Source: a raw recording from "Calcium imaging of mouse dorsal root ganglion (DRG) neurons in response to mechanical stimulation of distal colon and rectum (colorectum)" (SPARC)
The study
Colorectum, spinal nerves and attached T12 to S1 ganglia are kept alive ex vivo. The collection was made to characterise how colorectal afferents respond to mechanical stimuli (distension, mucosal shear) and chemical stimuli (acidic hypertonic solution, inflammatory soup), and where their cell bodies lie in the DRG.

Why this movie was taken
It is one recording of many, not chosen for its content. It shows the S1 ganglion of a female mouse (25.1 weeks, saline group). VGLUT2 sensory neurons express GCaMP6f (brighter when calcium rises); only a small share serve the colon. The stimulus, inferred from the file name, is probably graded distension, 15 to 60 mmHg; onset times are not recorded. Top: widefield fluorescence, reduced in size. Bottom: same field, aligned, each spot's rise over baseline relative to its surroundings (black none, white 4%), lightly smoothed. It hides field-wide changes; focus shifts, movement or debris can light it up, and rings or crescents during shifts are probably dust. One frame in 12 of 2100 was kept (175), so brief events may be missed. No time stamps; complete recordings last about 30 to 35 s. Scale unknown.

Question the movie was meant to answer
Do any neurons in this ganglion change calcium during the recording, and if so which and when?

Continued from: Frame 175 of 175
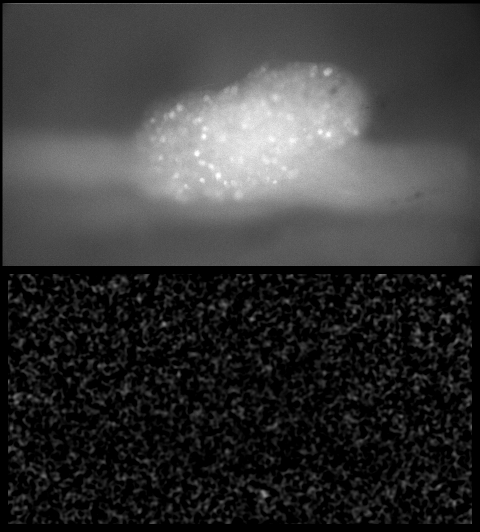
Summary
The S1 ganglion houses sensory neurons, a few of which serve the colorectum. Stretch should depolarise their endings, and spikes reaching the soma should open calcium channels and brighten GCaMP6f until calcium is cleared. Over about 35 s (estimated), no soma did this independently of movement.

What the ganglion did was move on a schedule. It was pulled out of place four times, at about 4.6 to 9.5, 11 to 16, 17.5 to 22.5 and 24 to 29 s, each time for about 5 s with releases of about 1.5 s between. The pulls grew from about 0.5 to 1.3 small soma diameters. Two other recordings of this ganglion at other focal depths moved at nearly the same times, and two L6 distension recordings had the same pattern of four pulls on an earlier start, whereas a mucosal shear recording did not. Published distension steps last 5 s at 15, 30, 45 and 60 mmHg [PMC6513768]. These pulls therefore probably mark the four steps, passed on through the nerve.

Somata around the ganglion's rim tended to brighten with the pulls and central ones to dim, and the reverse at release, by 1 to 3%. A focus change across a dome-shaped ganglion explains this better than firing. The crescents flipped sides at each large jump and are dust on the optics.

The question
No neuron in focus shows a calcium change that can be separated from movement, so no response can be timed. The right-margin soma was the most visible candidate (frames 88 to 112 and 121 to 145), but its course is almost the mirror image of the upper-middle soma's and is shared by other rim cells. After removing the shared movement signal, no soma departs by more than about 1%. A test rise of 3% in one sampled frame, or 1.5% for a second, would usually have stood out.

The method can see real responses. In a recording of this ganglion at another depth, one soma rises by about 5% over 1.5 s, starting near the first pull, and again by about 4% late in the recording; the same spot is flat here. Several L6 somata fire repeatedly in another mouse. Spikes between sampled frames, deep cells, small signals that follow the pulls exactly and field-wide changes could still be missed. Few responders are expected: S1 held only 8.3% of 791 colorectal afferents in one study [PMC6513768]. This does not show insensitivity to distension.

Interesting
1. Rim and central somata change in opposite directions with each pull (clearest between frames 1 to 22 and 121 to 145). The pattern is certain; a focus shift is the likely cause, and firing in any one rim cell is doubtful. Imaging several depths at once, or a calcium-insensitive reference, would separate the two.

2. Scattered somata stay much brighter than their neighbours, including a chain in the left half (frames 1 and 175). The difference is certain; its cause is not. It could reflect reporter level, depth, cell type or high resting calcium. Ratiometric calcium imaging, followed by staining for reporter and subtype markers, would separate these.

3. The ganglion does not return fully after each pull, staying about half a soma's diameter from its start at the end. The displacement is certain; slow relaxation of stretched nerve and gut is a guess. Record pressure and gut diameter alongside displacement, and section the nerve to test mechanical coupling.

